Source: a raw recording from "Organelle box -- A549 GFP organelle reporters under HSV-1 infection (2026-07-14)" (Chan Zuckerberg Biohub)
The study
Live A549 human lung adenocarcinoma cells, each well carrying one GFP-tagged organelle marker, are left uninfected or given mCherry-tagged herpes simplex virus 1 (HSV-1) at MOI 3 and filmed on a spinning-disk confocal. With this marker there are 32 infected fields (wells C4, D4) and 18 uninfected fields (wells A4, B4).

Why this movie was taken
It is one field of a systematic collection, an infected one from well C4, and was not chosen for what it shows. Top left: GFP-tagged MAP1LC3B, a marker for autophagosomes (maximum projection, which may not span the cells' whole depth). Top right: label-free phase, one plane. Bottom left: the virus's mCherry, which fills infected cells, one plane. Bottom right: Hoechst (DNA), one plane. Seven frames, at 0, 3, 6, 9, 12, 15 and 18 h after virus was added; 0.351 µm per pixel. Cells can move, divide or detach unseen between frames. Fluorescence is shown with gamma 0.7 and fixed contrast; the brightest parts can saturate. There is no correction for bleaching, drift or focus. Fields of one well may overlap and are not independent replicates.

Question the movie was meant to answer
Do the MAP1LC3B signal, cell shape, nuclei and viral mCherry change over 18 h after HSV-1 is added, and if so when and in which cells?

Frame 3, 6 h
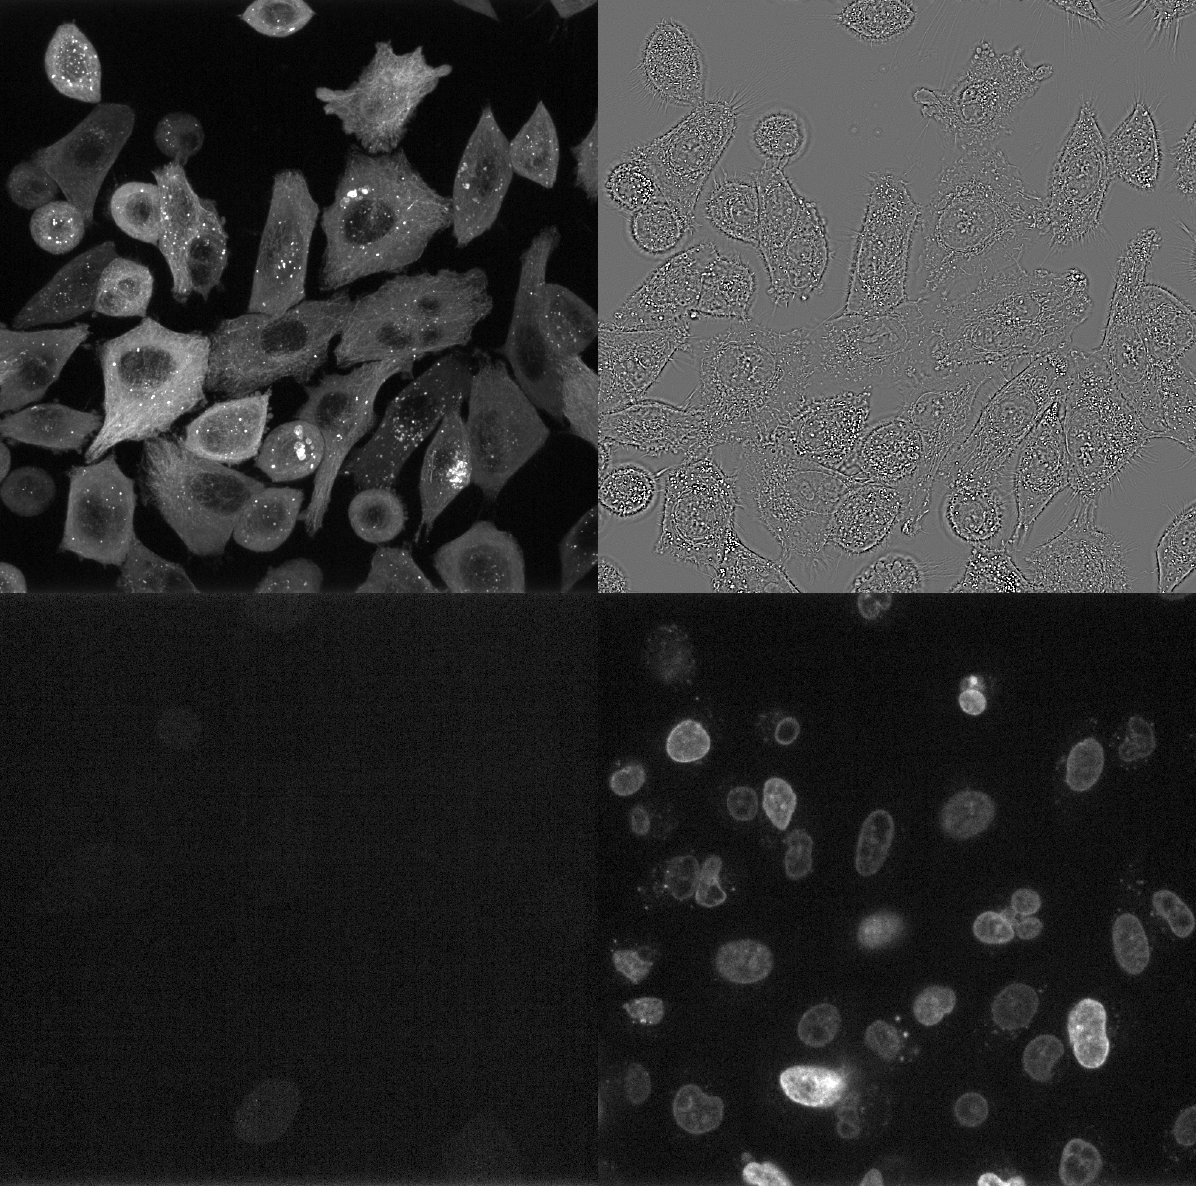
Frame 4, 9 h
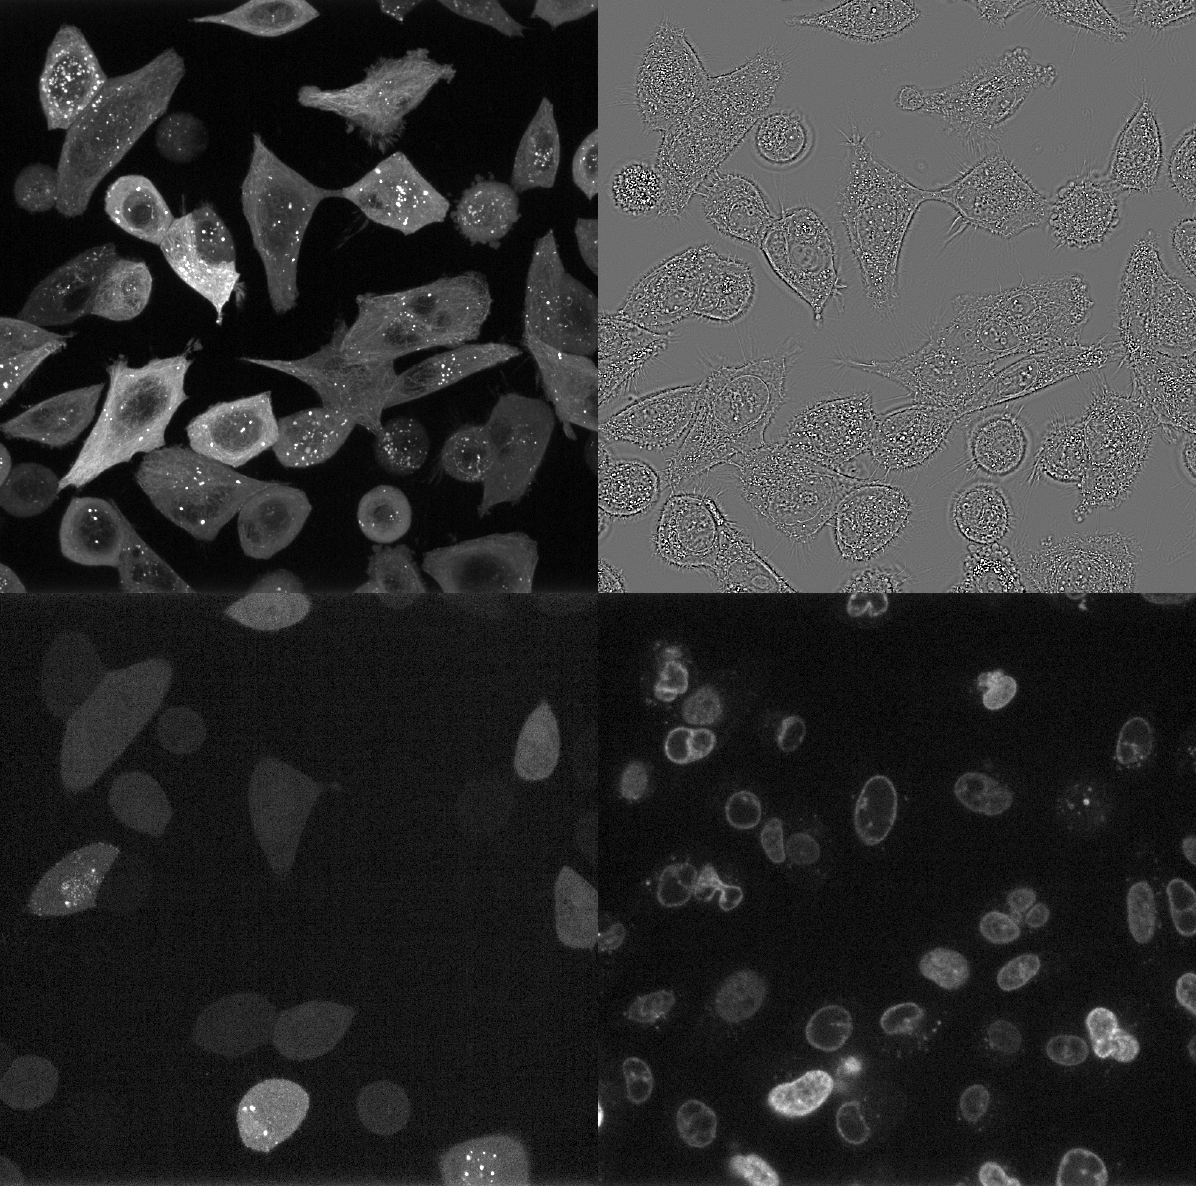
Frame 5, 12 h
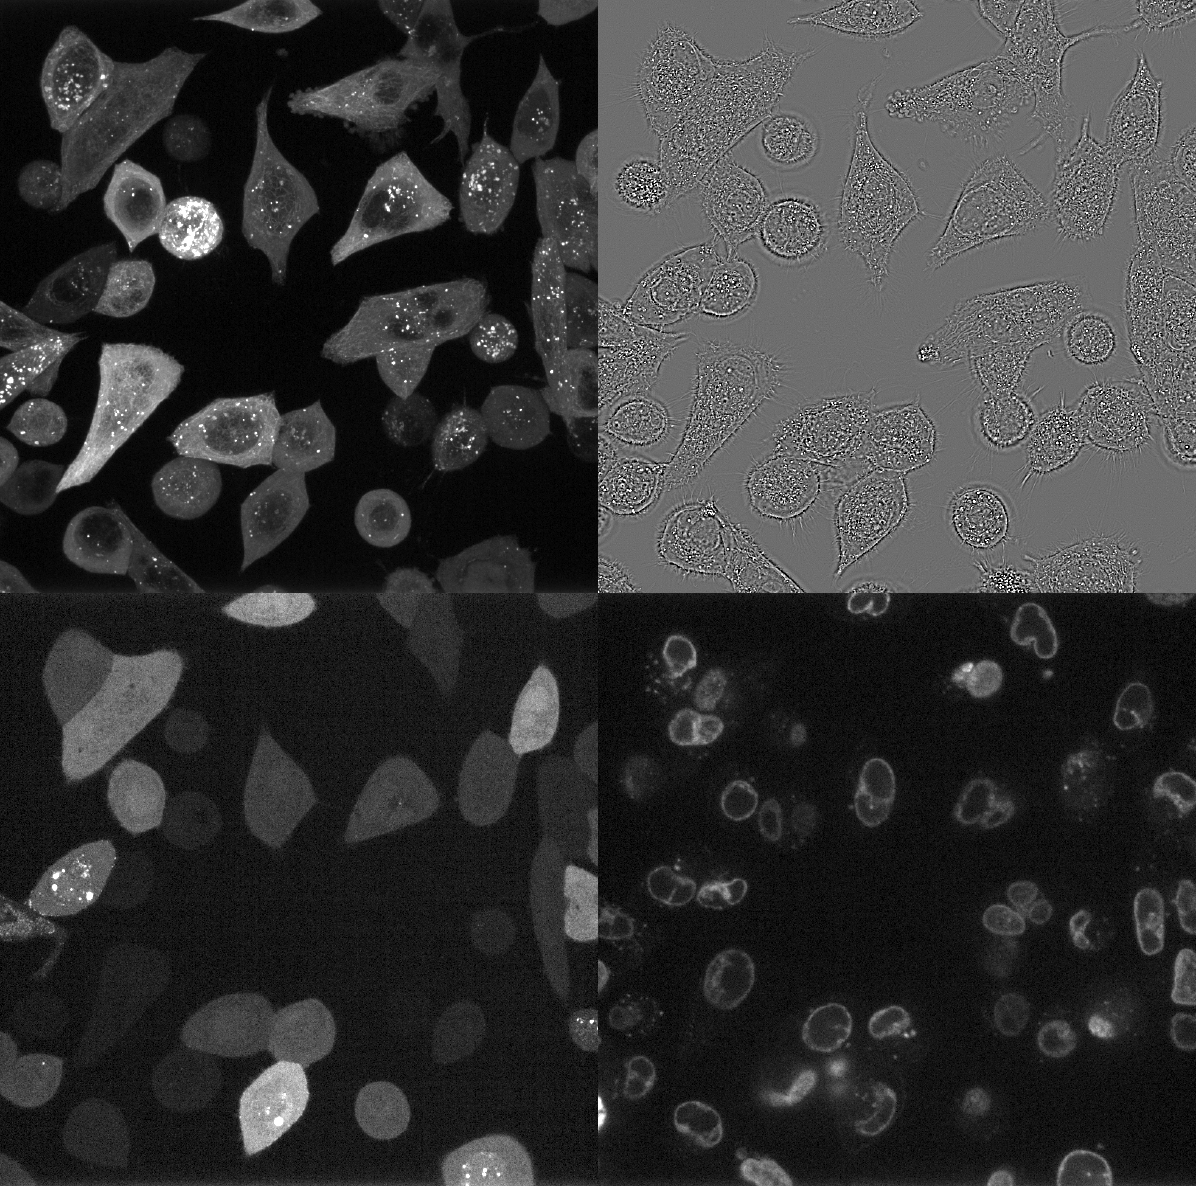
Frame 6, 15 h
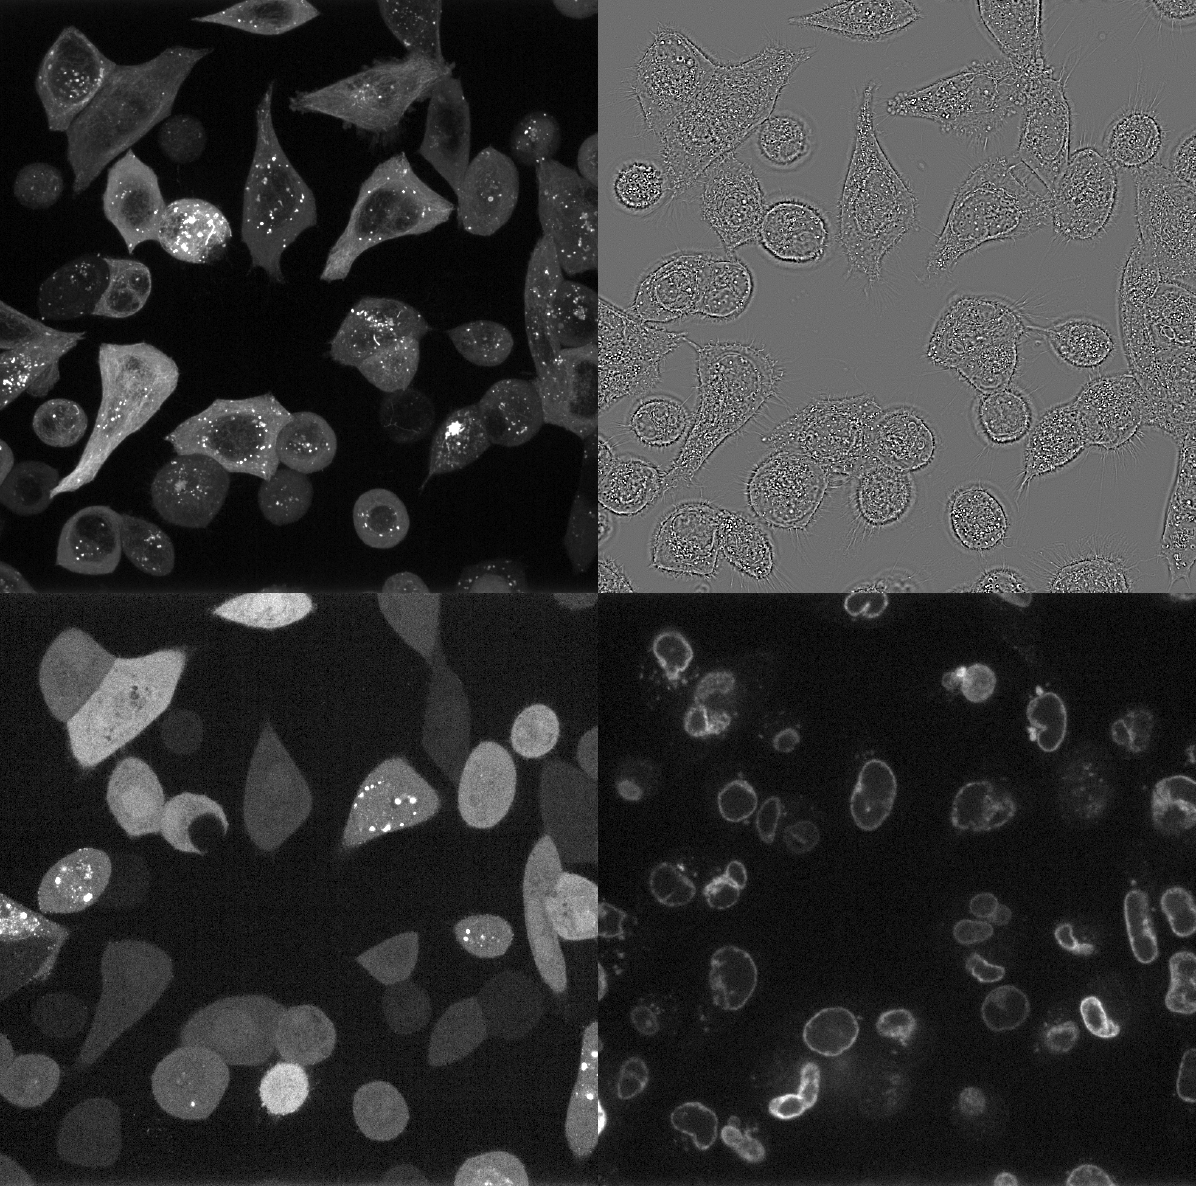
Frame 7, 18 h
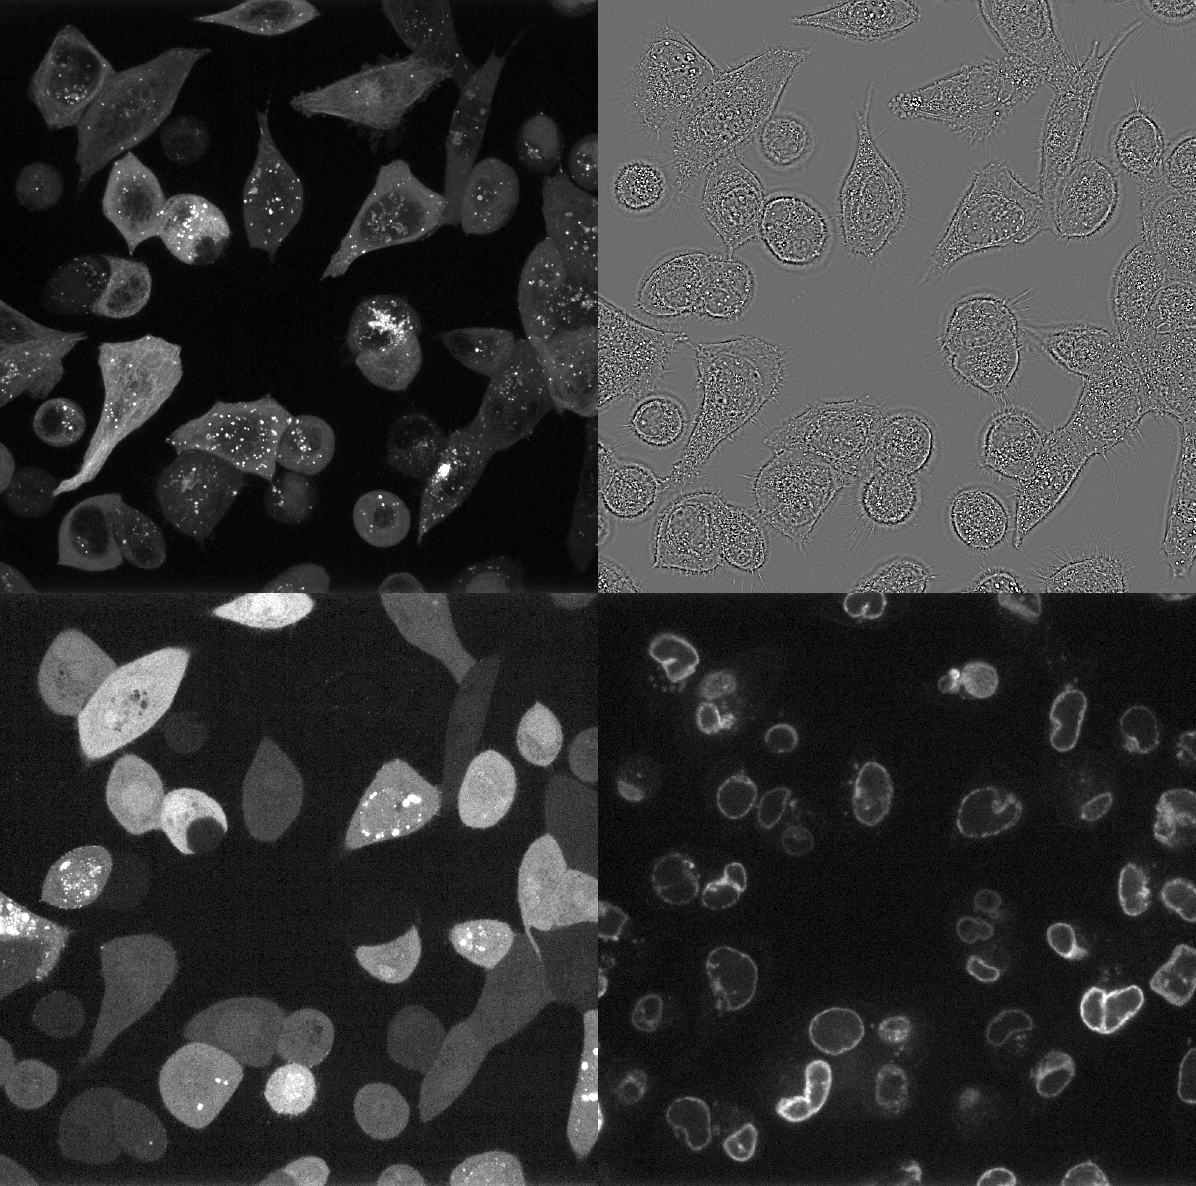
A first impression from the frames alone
Some infected cells pack viral-reporter mCherry into bright bodies that mostly lack LC3B. Seen: discrete mCherry bodies appear on top of diffuse mCherry. In the cell right of the elongated central one they go from a single spot to many between 12 and 15 h and enlarge by 18 h, while its bright perinuclear LC3B cluster is lost. Several cells with equal or stronger diffuse mCherry, such as the bright cell at the top edge and the large spread cell at upper left, show no comparable bodies, so expression level alone does not explain them. Known: mCherry resists acid and proteases better than GFP. Inference: these cells may deliver cytoplasm to lysosomes, so autophagic flux may run in a subset of infected cells despite viral restraint. Aggregated mCherry is the main alternative.

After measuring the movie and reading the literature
Many viral red bodies sit in the nucleus
In some herpes-infected lung cells the red viral reporter gathers into bright bodies, and about three quarters of the large ones in the cells examined lie inside the nucleus or at its rim, which fits viral material collecting in the nucleus better than cell contents being sent to lysosomes.

What cannot be tested here comes first: no lysosome, acidity or capsid marker is present, the virus construct is not named, and my check of channel registration was inconclusive.

The red bodies are real. With one detector applied to whole fields and no hand-picking, the last frames hold 42 in the main movie, 26 in C4_0, 6 in D4_7, 1 in D4_11 and none in two uninfected fields; seven of the 75 look like false hits on thin processes. So they repeat clearly in two of three infected movies. In the cell right of the elongated one, body pixels go from 6 at 12 h to 499 and 794 at 15 and 18 h, while its LC3 cluster dwindles, beginning before bodies form. LC3B is not enriched: 12 of 184 bodies exceed 1.5 times their surroundings. Diffuse mCherry does not predict them in rough segments (p = 0.84).

The lysosome inference is not supported, because of location. In 16 hand-picked cells, 45 of 100 large bodies lie more than 1 µm inside the Hoechst ring (24 expected by area), 29 on the rim (20.5), and 26 outside (55 expected). LC3 puncta in the same cells go the other way, 38 inside against 60 expected, so the outlines can tell the two patterns apart. Thirteen of 16 cells have a large body deep inside. The claim is limited to these cells. Three measurements go against it or weaken it: the first reader's main example has bodies only on the rim, where inner and outer face cannot be separated; an earlier, poor automatic outline showed no enrichment; and a quarter of bodies are cytoplasmic and could be lysosomal or viral particles.

Could processing produce it? mCherry and Hoechst are single slices, so projection does not place these bodies in the nucleus, provided the slices share a plane, which I assume. The GFP projection could hide faint LC3. Saturation limits sizes only.

Herpesvirus capsids form in the nucleus. The nearest paper I opened, PMC3432071, shows nuclear aggregates of fluorescently tagged VP26 in a share of cells that rises with time. In PMC3116869 a VP26 fusion marks the nucleus while a free red reporter fills the cell. The bodies here look like the first pattern on top of the second. That they hold capsid protein is inference; reporter aggregation in the nucleus is the main rival.

What is left as new is small: smooth and body-bearing A549 cells side by side in one infection, cause unknown. Sequencing the reporter locus and staining for VP5, lamin and LAMP1 would decide it. As evidence on autophagic flux, the bodies say little.

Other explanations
1. Lysosomal mCherry (the first reader's inference): about 10% for most bodies, not excluded for the 26 of 100 outside and some rim bodies. For: LC3 cluster dwindles in one cell. Against: 45 of 100 deep inside the Hoechst ring; only 14 in the 3-10 px shell around the nucleus, where perinuclear lysosomes should be rich (19.8 expected).
2. Aggregation of the free reporter in the nucleus, without capsid proteins: about 25%. For: record describes a cell-filling reporter. Against: no relation to diffuse level (p = 0.84, a check, weak).
3. Bodies above or below the nucleus: about 5%. Against: mCherry and Hoechst are single slices, though assumed to be the same plane; the LC3 projection, which should suffer more, shows depletion.
4. Channel misregistration: about 5%. It could move rim bodies; it is a poor account of bodies deep inside in 13 of 16 cells.
5. Bleed-through, noise or saturation: below 2% for existence. Saturation (134-223 px in the example cell) limits size and brightness.

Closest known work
PMC3432071 (passages read), the nearest: same - HSV-1 with tagged VP26 gives nuclear bodies, 25% of nuclei at 6 h and 70% at 10 h for a GFP strain, few and late for mRFP; the aggregates often lack capsids. Differs - known fusion, mainly Vero cells, no LC3. Left as new: only that such bodies appear in a minority of A549 cells beside smooth ones, with LC3 not enriched.
PMC3116869 (passages read): pseudorabies VP26-mRFP marks nuclei then cytoplasmic puncta, while free dTomato fills the cell; another virus, neurons.
PMC12716837 (passages read): eYFP-VP26 particles in U2OS nuclei.
PMC8673650 and PMC2913958 (openings only): capsids and marginated chromatin; nuclear aggregation of mutant capsids.

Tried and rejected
Automatic Hoechst thresholds gave no nuclear enrichment (25 of 70 large spots in main frame 7, expected 0.33); overlays showed poor outlines and cell edges counted as spots. Seeded outlines on cells hand-picked for visible bodies gave 73 of 103 large bodies nuclear against about 42; outlines were widened by 2 px, so a check split inside, rim and outside. Hand-picking means this measures place, not frequency. First unselected gallery was swamped by cell edges and replaced. In the a check gallery I place about 49 of 68 bodies in or on nuclei, by eye, not blind. Checks returned no output and were rerun as 30 and 35. Registration test inconclusive. Fractions of cells with bodies (7/35, 5/24, 2/12, 1/20 segments) are rough: merged cells, missed faint bodies. Cell-edge puncta were seen but never counted.

